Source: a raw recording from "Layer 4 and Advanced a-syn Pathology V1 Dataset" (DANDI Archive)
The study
Alpha-synuclein preformed fibrils, which seed Lewy-like aggregates, were injected into mouse primary visual cortex (V1), and neuronal calcium was imaged there in living mice: layer 4 at 3-6 months after injection, and another mouse line at a later stage.

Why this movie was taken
It is one of many raw recordings collected to follow neuronal activity after injection, not chosen for what it shows. It is a run labelled DG (read as drifting gratings) in a Scnn1a-Cre:GCaMP8s mouse at 3 months; whether this mouse got fibrils or was a control is not stated. GCaMP8s, mainly in layer 4 excitatory neurons, brightens when they fire; it does not label aggregates. Two-photon, single plane. Left: fluorescence, fixed contrast. Right: same field, dF/F against each pixel's 30th percentile in this clip, 0% black to +91% white; fine speckle is noise, embossed edges are motion. Raw rate 10 frames/s, 4 averaged: 0.4 s per frame, 150 frames, 0-59.6 s, cut from near the end of a 1500-frame run. Rigidly aligned, smoothed; bleaching not corrected. Stimulus times and scale are not recorded; the picture may be rotated or mirrored.

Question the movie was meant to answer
Which labelled cells change in calcium signal during the visual stimulation run, when, and are any changes shared between cells?

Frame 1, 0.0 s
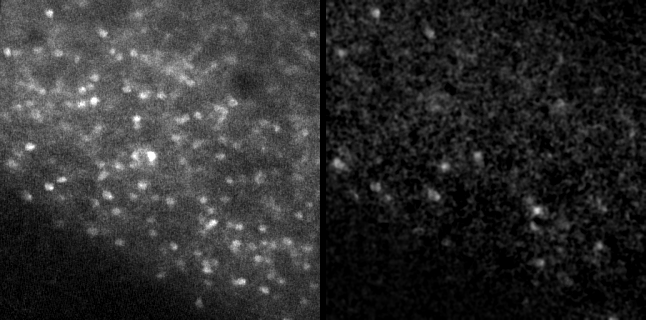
The neurons here are mainly layer 4 excitatory cells of mouse V1, the main cortical target of visual input from the thalamus. Local circuits amplify that tuned input (PMC5199194) under the control of unlabelled inhibitory cells, and layer 4 passes it chiefly to layer 2/3. When a cell fires, calcium enters through voltage-gated channels and binds GCaMP8s, so its soma brightens within a fraction of a second and fades as calcium is cleared. In mouse V1, drifting gratings usually drive sparse subsets with matching orientation preference; running about doubles excitatory activity during gratings but changes it little in darkness (PMC5030095). Fibril-seeded alpha-synuclein could disturb this balance, as in somatosensory cortex, where seeded mice responded more during whisking (PMC8643497), but this mouse's treatment is unknown and aggregates are unlabelled.

Scores of somata stand out from a haze of labelled processes and out-of-focus light; the round dark gap is probably a vessel, and the dark corner has few labelled cells, perhaps lying outside the labelled layer or in shadow. Resting brightness mixes indicator level with calcium, so it is a poor guide to firing. Against their own baselines, only about a dozen scattered cells are raised, most strongly one with a weaker neighbour, while most others stay near baseline. The haze is mildly raised, by about 7%. The network is therefore sparsely active, with no population-wide burst of somata; whether a grating is on cannot be told.

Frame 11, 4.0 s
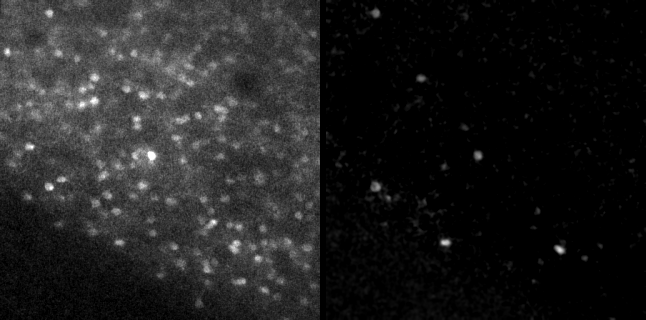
Layer 4 activity passes between small sets of neurons while a broad signal rises and then falls steeply. Two adjacent neurons near the dark corner brighten together by 0.8 s, sag to about half by 1.6 s and rise together again by 2.4 s before fading, which fits common input or similar tuning, though two episodes cannot prove either. One neuron of the ring-like cluster peaks from about 0.8 to 2.8 s, longer than GCaMP8s usually takes to decay after a brief burst, so it probably keeps firing. A cell at the field's edge flares from 2.0 to 2.4 s; by 3.2 s three widely separated others have risen and remain raised at 4.0 s.

The haze between somata jumps by about 10% in one 0.4 s step at 2.0 s, most strongly away from the dark corner, holds to 2.8 s, and then loses about a fifth of its brightness by 4.0 s. Changing thalamic drive or arousal could alter calcium in many processes at once. However, the dark vessel gap, which should hold no labelled processes, falls by the same fraction, so much of this signal is out-of-focus light or a change in whole-field brightness, and it is a weak guide to local neuropil activity. Only a few somata stay above baseline through the fall.

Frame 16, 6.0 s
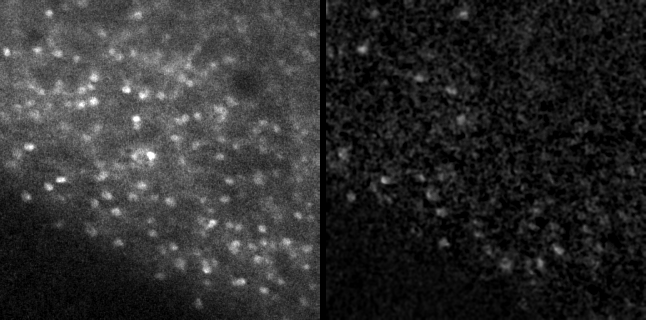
The active set of layer 4 neurons turns over, then the broad signal returns. Most cells raised at 4.0 s decay over the next second or so, including the one in the ring-like cluster, suggesting its sustained firing has stopped, although one beside the dark corner stays about half raised to 5.6 s. By 4.8 s others begin to take over: one near the field's edge, strongest from 5.2 to 5.6 s, the neighbour of a fading cell by the dark corner, and a loose group above the ring-like cluster. Neighbours active at different times suggest partly separate drive, perhaps different tuning.

The haze stays low through 4.8 s, then climbs broadly to 6.0 s, after the first new somata brighten. Renewed thalamic or recurrent input, or rising arousal, could raise calcium across many processes this way. The dip and recovery could be a slow shared fluctuation, but crescent-shaped edges on some cells at 6.0 s point to slight tissue movement, so a focus change remains possible.

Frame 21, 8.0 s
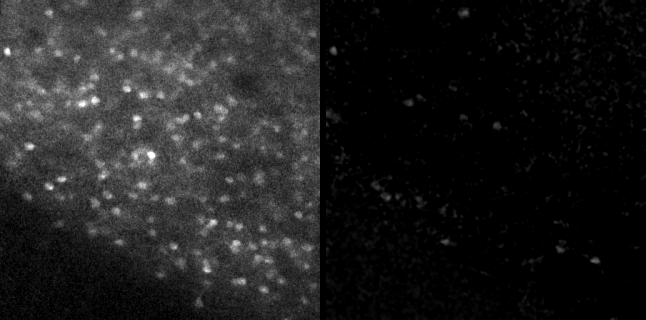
A short relay of brief bursts runs through a few layer 4 neurons before the shared signal falls again. Two neighbours bordering the dark corner and a third just beyond them are raised together at 6.4 s. One neighbour is already fading at 6.8 s while the other peaks, and both are near baseline by 7.6 s. These transients are short enough to reflect brief bursts cleared at about the indicator's own decay rate, unlike the sustained response seen earlier. The partial overlap suggests some shared input but separate spike timing. A distant cell stays high from 6.8 to 7.2 s, and one above the ring-like cluster rises at 7.2 s as these fade.

The neuropil declines unevenly, lingering on one side at 7.2 s, then drops across the field by 8.0 s. This second drop, about 4 s after the first, could follow stimulus cycles or arousal, but two are too few to show a rhythm. Thin edges on several cells at 8.0 s keep focus or tissue movement possible.

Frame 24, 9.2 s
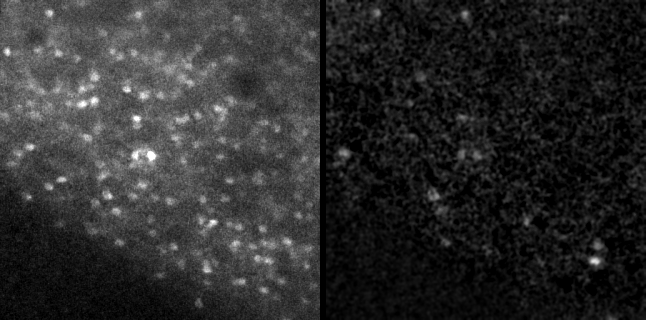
Layer 4 activity passes to a new, mostly sparse set of neurons, and the shared signal then returns. By 8.4 s a neuron near the upper end of the dark corner's border has brightened, along with two neighbours farther along it; one of that pair is mostly back down by 8.8 s while the other stays raised. Two cells of the ring-like cluster rise together by 8.8 s and hold to 9.2 s, whereas the cell above them is already weakening. Across the field, a neuron weakly active at 8.0 s becomes the strongest responder, joined by its neighbour, so it probably keeps firing.

The neuropil stays low at 8.4 s and climbs broadly through 9.2 s, again after the first somata. This second recovery follows a shorter low period than the first, which argues slightly against a fixed cycle. Renewed thalamic or recurrent drive, or arousal, could lift many processes together, but several somata dim as others appear between 8.4 and 8.8 s, so a focus shift may contribute.

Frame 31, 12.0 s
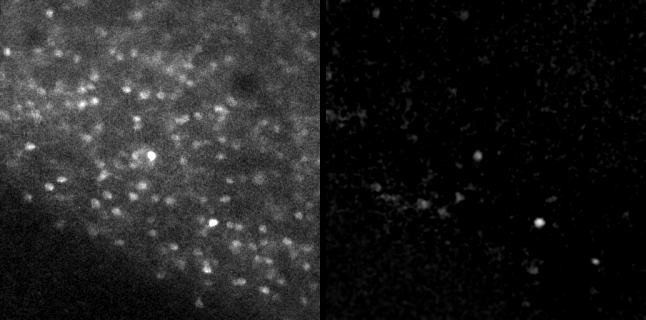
Layer 4 now shows its clearest shared response so far, followed by divergence among the same cells. By 9.6 s three neighbouring neurons between the ring-like cluster and the dark corner are raised together with a strong responder some distance away. Two of the three were already rising at 9.2 s, but the third and the distant cell jump from baseline in the same 0.4 s step. Near-simultaneous onset suggests common thalamic or recurrent input, perhaps similar tuning, though chance overlap is possible with so few cells. One of the trio peaks at 10.0 s and is mostly down by 11.2 s, while the other two outlast it and weaken by 12.0 s. The distant cell stays bright throughout, too long for one brief burst, so it probably keeps firing. Within the ring-like cluster, one of the two cells that rose together intensifies to a peak at 10.8 s and holds to 11.6 s while its partner falls back, so they do not share all their drive.

The haze wavers, then drops by 12.0 s nearly to its earlier lows. Several somata stay raised through this drop, so their activity is partly separable from the broad signal, whose cause remains unclear.

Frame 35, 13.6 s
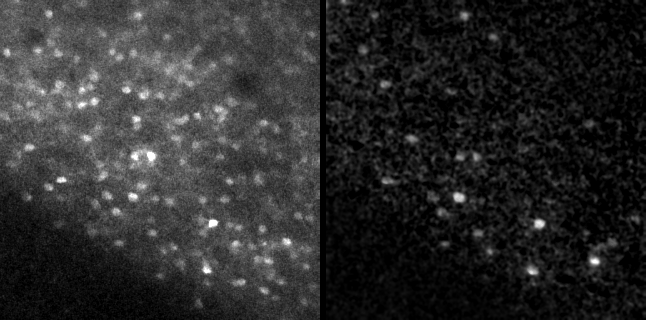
Layer 4 recruits a wider, more scattered set of neurons as the broad signal returns. The haze bottoms at 12.4 s, about as low as in earlier dips, then rises across the field within one 0.4 s step and stays up. This time several somata rise in that same step rather than before it, as a common thalamic, recurrent or arousal-related drive could produce. However, the dark vessel gap brightens by a similar fraction and a few faintly raised cells near the dark corner fade, so a change in focus or whole-field brightness could explain part of it.

Later onsets are harder to blame on this because the haze is then steady. Between 13.2 and 13.6 s a neuron between the ring-like cluster and the dark corner jumps from near baseline to among the brightest, and another near the far end of the corner's border brightens strongly in the same step. The distant, long-active neuron had sunk to about half its 12.0 s signal and now rebounds with them, so its long response is probably a series of bursts, this one perhaps driven by input shared with the other two. Within the ring-like cluster, the quieter partner rejoins its neighbour from 12.8 s, suggesting partly shared input.

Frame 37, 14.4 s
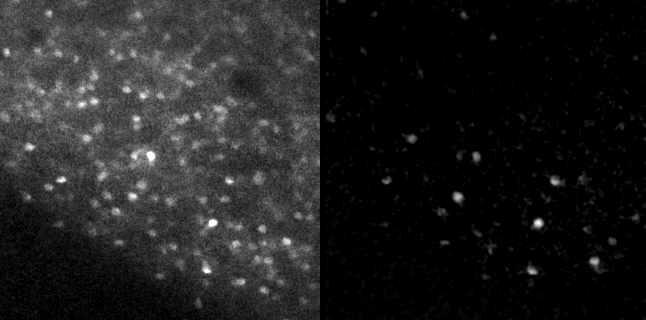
Layer 4 loses its broad signal again, and its strongest responders weaken with it while staying clearly raised. The haze falls in steps, unevenly at 14.0 s with a patchy remnant, then across nearly the whole field by 14.4 s. Several weakly raised somata sink with it. In that last step the brightest cells, including the long-active neuron and the one that jumped at 13.6 s, each lose about a third of their signal. Their shared drive may have ended, letting calcium clear in parallel, although part of the loss comes from the falling haze. The earlier lows came roughly 4 s apart, but this one follows only about 2 s after the last, which weakens the idea of a fixed stimulus-locked cycle and fits irregular arousal or network fluctuations, or tissue movement, better.

One neuron, on the vessel's side of the strongest responders, joins late: near baseline at 13.6 s, it is clearly raised by 14.0 s and still partly up at 14.4 s, so it was probably recruited by its own input. In the ring-like cluster one partner fades while the other holds, so these two separate again after their brief joint response.

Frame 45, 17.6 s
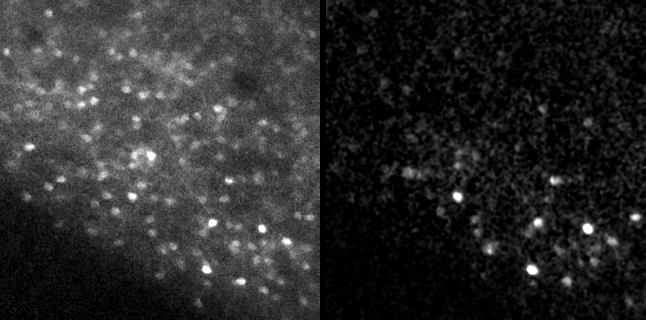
Layer 4 falls nearly quiet and then produces a stronger shared response than the earlier trio. The neuron between the ring-like cluster and the dark corner loses most of its signal by 15.6 s, while two cells beside that corner rise briefly. By 16.0 s the long-active cell is only faintly raised, and the one near the far end of the corner's border is about the only neuron still clearly up. Within the next 0.4 s, four spaced neurons, those three and one nearer the corner, brighten strongly together. Two start from little or no visible elevation, and a few weaker cells rise with them. A common thalamic or recurrent volley, perhaps at a grating onset, probably drove this.

The haze rises mainly around these cells at first and spreads more widely by 17.6 s. A uniform focus shift would not easily produce this regional start, although tilt could contribute. Most of the group stays bright while one member flickers and ends weaker, suggesting continued firing in some cells. By 17.2 s another neuron and one at the field's edge become strong, and the cell on the vessel's side reactivates at 17.6 s, so recruitment continues after the shared onset.

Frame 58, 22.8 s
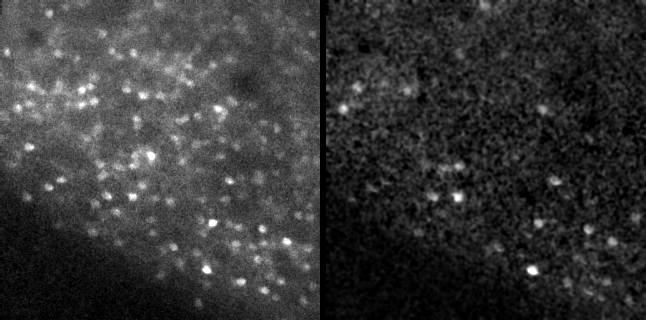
The shared layer 4 response winds down, and activity then spreads to a separate group of neurons. The members that fired together from 16.4 s do not decay in step. The neuron between the ring-like cluster and the dark corner stays very bright to 18.8 s and is mostly down by 20.0 s, while the vessel-side cell peaks around 18.8 to 19.2 s. The long-active neuron fades by 19.6 s, and the strongest member, near the far end of the corner's border, holds to 19.6 s before weakening. This staggered decay suggests that shared input started the response but each cell's own drive set its length.

As they fade, two close neighbours at the edge of the ring-like cluster become prominent in turn, one by 19.6 s and the other by 20.4 s. By 21.2 s the strongest member and the neuron between the cluster and the corner are up again, now joined by a close neighbour of the latter and two distant neurons on the far side of the cluster. Two more cells near those distant neurons are raised by 22.0 s, one at the field's edge. Such local recruitment could reflect a stimulus driving differently tuned cells.

The haze stays low at 20.0 s and is broadly raised by 22.8 s, mostly in the last step; dark spots beside some cells then suggest tissue movement contributes.

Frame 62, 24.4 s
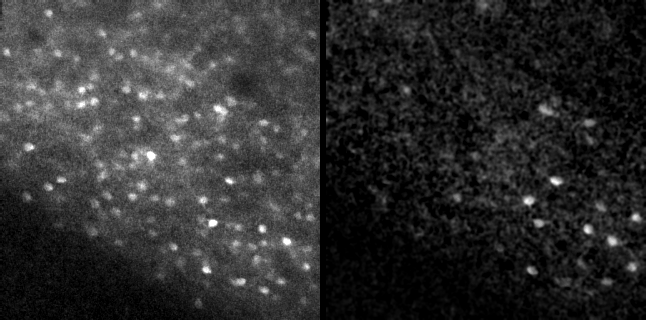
Layer 4 activity moves from one part of the labelled population to another while the broad signal eases. The neurons on the far side of the ring-like cluster fade from 23.2 s. Between the cluster and the dark corner, one cell drops quickly while its neighbour declines more slowly to 24.4 s, so their shared response again ends unequally. Two cells beside the dark corner rise at 23.6 s and are gone by 24.4 s; their crescent edges at 24.0 s make tissue movement a possible contributor.

On the vessel's side, about eight spaced neurons become prominent from 24.0 to 24.4 s. Several were already weakly raised, so this is partly strengthened firing, but one near the strong responders and another closer to the vessel are newly bright. The strongest cell at 22.8 s weakens meanwhile. Opposite changes in nearby cells argue against a simple focus shift. Common thalamic or recurrent drive, perhaps from a new stimulus, could recruit this group, though its members rise over two or three steps rather than all at once. The haze has come down from its 22.8 s peak but is still mildly raised across most of the field, most visibly in a patch between this group and the cluster.

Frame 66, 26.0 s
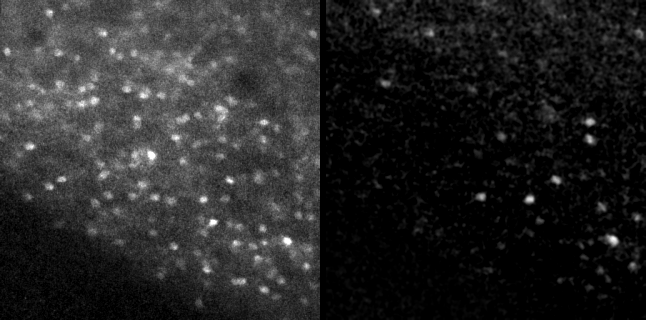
The vessel-side layer 4 group breaks up, leaving a persistent subset while other neurons join. Several of its members fade within about a second, but one of the strongest brightens through 25.2 s and is still high at 26.0 s. Two other prominent members stay raised, one weakening toward the end. Such unequal durations fit common input starting the response, with each cell's own drive or adaptation shaping how long it lasts.

Two close neighbours near the vessel strengthen together at 24.8 s from weakly raised levels, and both hold to 26.0 s. This suggests shared input and probably continued firing. Later, separate neurons rise: a distant one peaks at 25.6 s, while another between the ring-like cluster and the dark corner strengthens to 26.0 s.

The haze eases to 25.6 s, then drops over the part of the field nearer the dark corner while rising slightly in the band farthest from it. Withdrawal of shared drive would not easily raise one side as the other falls, so tissue tilt is a likely contributor. The persistent somata again show activity partly separable from this signal.

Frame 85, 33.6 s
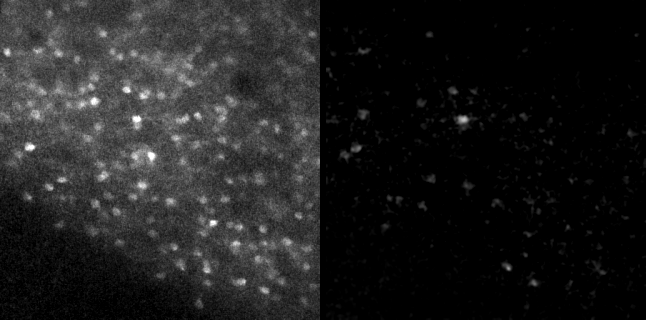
Layer 4 activity leaves the vessel's side and settles into weaker, overlapping responses, notably in three neighbouring neurons above the ring-like cluster. The earlier persistent cells are mostly near baseline by 27.2–28.4 s, so their strong firing has probably ended. One of the trio leads from 28.0 s, with the others faint. All three are up at 29.6 s, but then they separate: the first stays strongest to 31.2 s while the second has sunk nearly to baseline, the second leads at 32.4 s, and the third rises alone at 33.6 s. Partly shared thalamic or recurrent input with separate spike timing could produce this, although blurred edges at 33.6 s suggest movement contributes to the last peak.

Several neurons bordering the dark corner also rise at 29.6 s, and one at its upper end becomes the strongest cell of the interval at 30.0–30.4 s before fading within a second, as after a short burst. Elsewhere along the border, one brightens at 32.4 s and weakens by 33.6 s.

The haze dips for a single step at 28.0 s, falls again by 31.2 s, recovers at 32.4 s and reaches its deepest low of the movie so far at 33.2 s, when nearly all somata, the trio included, sink with it. Only the first dips leave trio cells raised, so cell activity and this signal are separable at some times but not at others.

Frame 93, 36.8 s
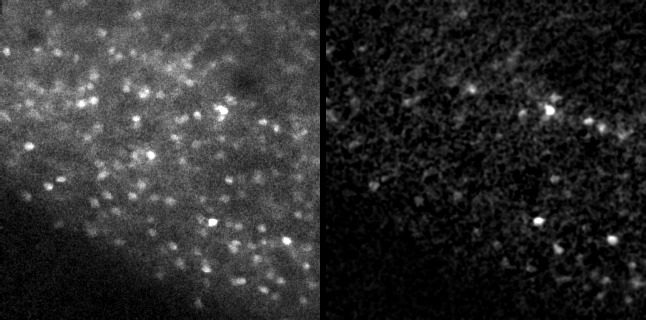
Layer 4 passes through a lull and then recruits a new group. The third neuron of the trio above the ring-like cluster strengthens to 34.0 s, stays high to 34.8 s and is mostly down by 35.6 s. Because it stays compact and bright after 33.6 s, its peak was probably mostly real firing rather than movement. As it fades, a neuron beside the dark corner responds briefly, peaking at 35.6 s.

Between 35.6 and 36.4 s, the same long-active neuron that led the earlier shared responses jumps again from near baseline to very bright, together with a neighbour nearer the dark corner, while cells near the vessel rise. One of a close pair there had been raised since 34.0 s; its partner now joins it. By 36.8 s another vessel-side neuron is strongest and a distant cell also flares, while one early responder weakens. Common thalamic or recurrent drive, perhaps a grating onset, could start this, with cell-specific input staggering peaks. The return of the long-active neuron without its earlier partners between the cluster and the corner suggests it can be recruited through different inputs.

The haze recovers, falls by 35.6 s, then rises again with this group, but far less than its brightest somata.

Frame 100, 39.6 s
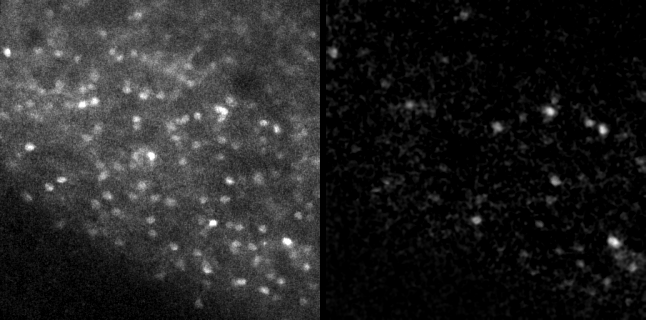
The recruited layer 4 group separates by response length, with a vessel-side core outlasting the rest. The strongest vessel-side neuron stays high to 39.2 s and only weakens at 39.6 s, and the distant cell that flared with it is also still raised. At about 3 s this outlasts a single brief burst, so both probably keep firing. The long-active neuron instead holds to 37.6 s, is down by half at 38.4 s and faint by 39.2 s, as if its firing stopped and calcium cleared. Between these groups, another cell, faint at 36.8 s, strengthens to a peak at 38.4 s and then declines.

The close pair stays co-active but trades the lead: one is stronger at 37.6–38.4 s, its partner by 39.2–39.6 s. Shared thalamic or recurrent input with separate spike timing or adaptation would fit.

The haze is clearly raised at 37.6 s, by about 10%, and back near its baseline by 39.6 s. The core persists through this fall, while a cell between it and the ring-like cluster strengthens, which a uniform focus loss would not easily produce.

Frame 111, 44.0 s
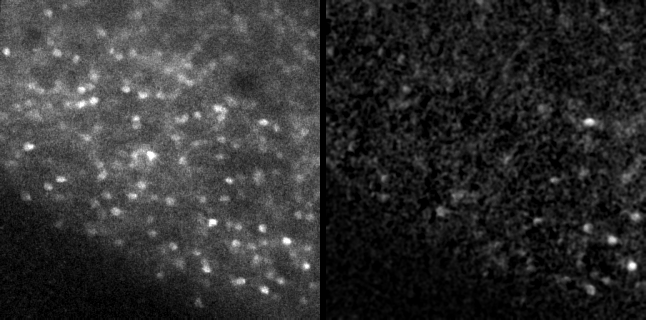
The layer 4 vessel-side core winds down as activity moves to other neurons. Its strongest cell fades gradually to a faint remnant by 43.2 s, and the close pair declines with it. The distant cell outlasts them, staying bright to 41.6 s, dimming by 43.2 s and rising again at 44.0 s, so it probably fires in renewed bouts. A cell between them peaks at 41.2–41.6 s, then weakens as a neighbour takes over at 42.4–43.2 s.

At 42.4 s several spaced neurons near the dark corner are raised while neuropil falls, perhaps through common input, but most weaken by 43.2 s. By 44.0 s one member of the close pair flares without its partner, so their input is only partly shared. A field-edge neuron already rising at 43.2 s also becomes very bright.

Neuropil nearly vanishes at 40.4 s, rises to 41.6 s, falls again, then rises broadly by 44.0 s. Flattened somata then suggest movement adds to this last rise.

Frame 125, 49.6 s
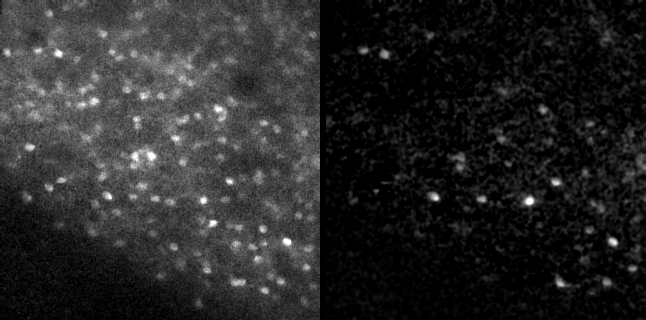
Layer 4 mounts another widely spread response, then hands activity to a smaller group. The field-edge neuron and the flaring member of the close pair stay bright at 44.8 s although the haze has eased, so their rise at 44.0 s was probably mostly firing rather than movement. By 46.0 s about ten spaced cells are strongly raised, spanning almost the whole field. A common thalamic or recurrent drive could coordinate them, but they accumulate over about 2 s, some starting by 44.8 s, so chance overlap of long responses could contribute.

The response ends unequally. The close-pair member fades from 46.4 s, two distant cells peak at 46.8 s and are about halved by 47.6 s, and the field-edge cell follows by 48.0 s. The haze lingers near the dark corner, with thin cell edges at 47.6 s showing tissue movement. As the group fades, a neuron on the far side of the field from the vessel brightens by 48.0 s and stays raised.

Between the ring-like cluster and the corner, one neuron stays raised from 46.0 to 49.6 s, probably still firing, while two others in a row with it strengthen from 48.8–49.2 s. They grow as the haze falls back to near baseline, most clearly near the corner, again separating cell firing from the broad signal.

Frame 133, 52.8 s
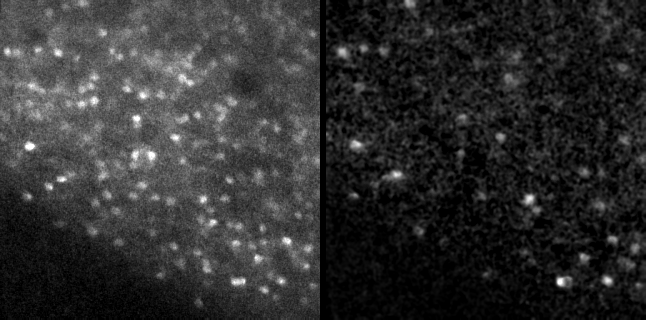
Layer 4 activity passes along small groups of neighbours while a few cells keep responding. In a row of three on the far side of the field from the vessel, one member is already raised, the middle neuron peaks from about 50.0 to 51.2 s, and the field-edge one is up by 50.8 s and leads by 52.4 s as the other two weaken. Shared thalamic or recurrent input with separate spike timing could produce this. A neuron near the upper end of the dark corner's border also rises at 50.8 s and stays raised; its stretched, two-lobed signal may include a neighbour or movement. Another near the field's edge climbs late to become strong by 52.8 s.

The strongest of the neurons that grew at 48.8 s stays bright for the whole interval, as does one near the far end of the corner's border, so both probably keep firing. Another of those that grew then declines by 50.4 s.

The haze rises gradually from near its baseline, with no single-step burst of somata. Instead, recruitment accumulates until about a dozen scattered cells are raised near 51–52 s.

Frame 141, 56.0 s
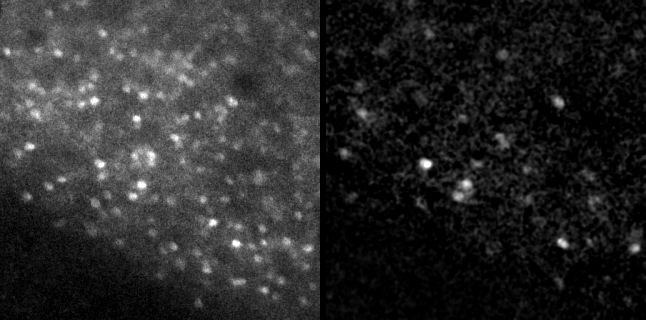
Layer 4 passes through a lull, then recruits a group around the ring-like cluster. Most cells active at 52.8 s fade by 54.4 s, including the two-lobed one on the dark corner's border, so their firing has probably stopped. A field-edge neuron instead brightens by 54.0 s.

Within one 0.4 s step to 54.8 s, two neurons between the cluster and the corner jump from near baseline to very bright, with a faint patch of haze around them, and a third cell toward the far edge of the field rises with them to a peak at 55.2 s. Shared thalamic or recurrent input could start all three and excite nearby processes. One of the pair is down by half at 55.6 s and near baseline at 56.0 s, as after a brief burst, while the other stays bright to 56.0 s and probably keeps firing. Of two close neighbours just below the cluster, one peaks at 55.2 s and the other, already weakly raised at 54.0 s, is strongest at 56.0 s; a neuron beside the vessel strengthens too.

The haze drops by 53.2 s and climbs to about 10% above baseline at 55.2 s before easing. Somata are stretched from 55.2 s through 56.0 s, the strongest movement so far, so weaker changes then are doubtful; the bright jumps at 54.8 s came before it.

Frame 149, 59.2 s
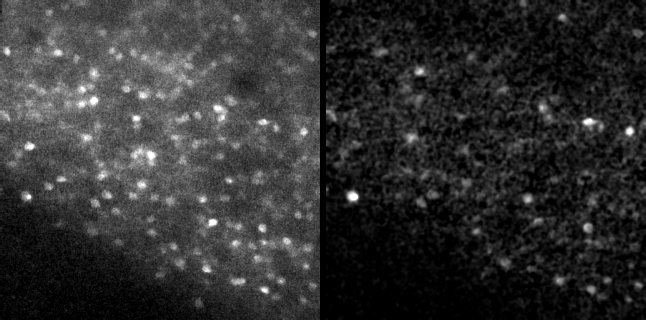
Layer 4 hands activity from the group around the ring-like cluster to one neuron, then to a widely spaced set. The cell between the cluster and the dark corner, the close pair below the cluster and the vessel-side cell are still strong at 56.4 s and fade gradually, keeping about half their signal at 57.2 s and mostly down by 58.0 s. This is slower than one burst would clear, so their firing probably tapers rather than stopping at once. Meanwhile the neuron that had stayed bright around 50 s jumps again at 56.8 s, stays very bright to 57.6 s and then levels off at about half signal through 59.2 s, suggesting a strong bout followed by weaker continued firing.

By 58.8 s a neuron at the upper end of the dark corner's border and two beyond the vessel near the opposite edge have risen, and all strengthen by 59.2 s. Common thalamic or recurrent input could link such distant cells. The haze, near baseline from 57.6 to 58.4 s, rises with them, but these compact somata brighten far more, so focus alone is unlikely. Without stimulus times, whether gratings drove this remains unknown.

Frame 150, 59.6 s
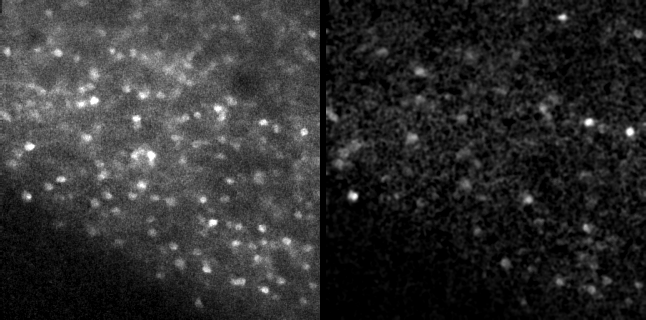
The widely spaced layer 4 set mostly holds for this last 0.4 s, but its members already begin to separate. The two neurons beyond the vessel stay strong, so their calcium has not yet cleared and they may still be firing. The one at the upper end of the dark corner's border dims slightly, while another at the field's edge on the vessel's side brightens. One step is too short to tell decay from a pause, but the opposite changes fit cell-specific drive on top of any shared input. The haze changes little.

Across the minute, activity is shared more than independent cells would show, with several to about ten neurons raised at once, but onsets are often staggered and endings unequal. This fits common thalamic or recurrent drive shaped by each cell's own input. Many cells stay active through lows of the haze, which also changes inside the dark vessel gap and so is a weak guide to local activity. Movement contributes at times. Without stimulus times, treatment or an aggregate label, neither gratings nor alpha-synuclein can be named as the cause.

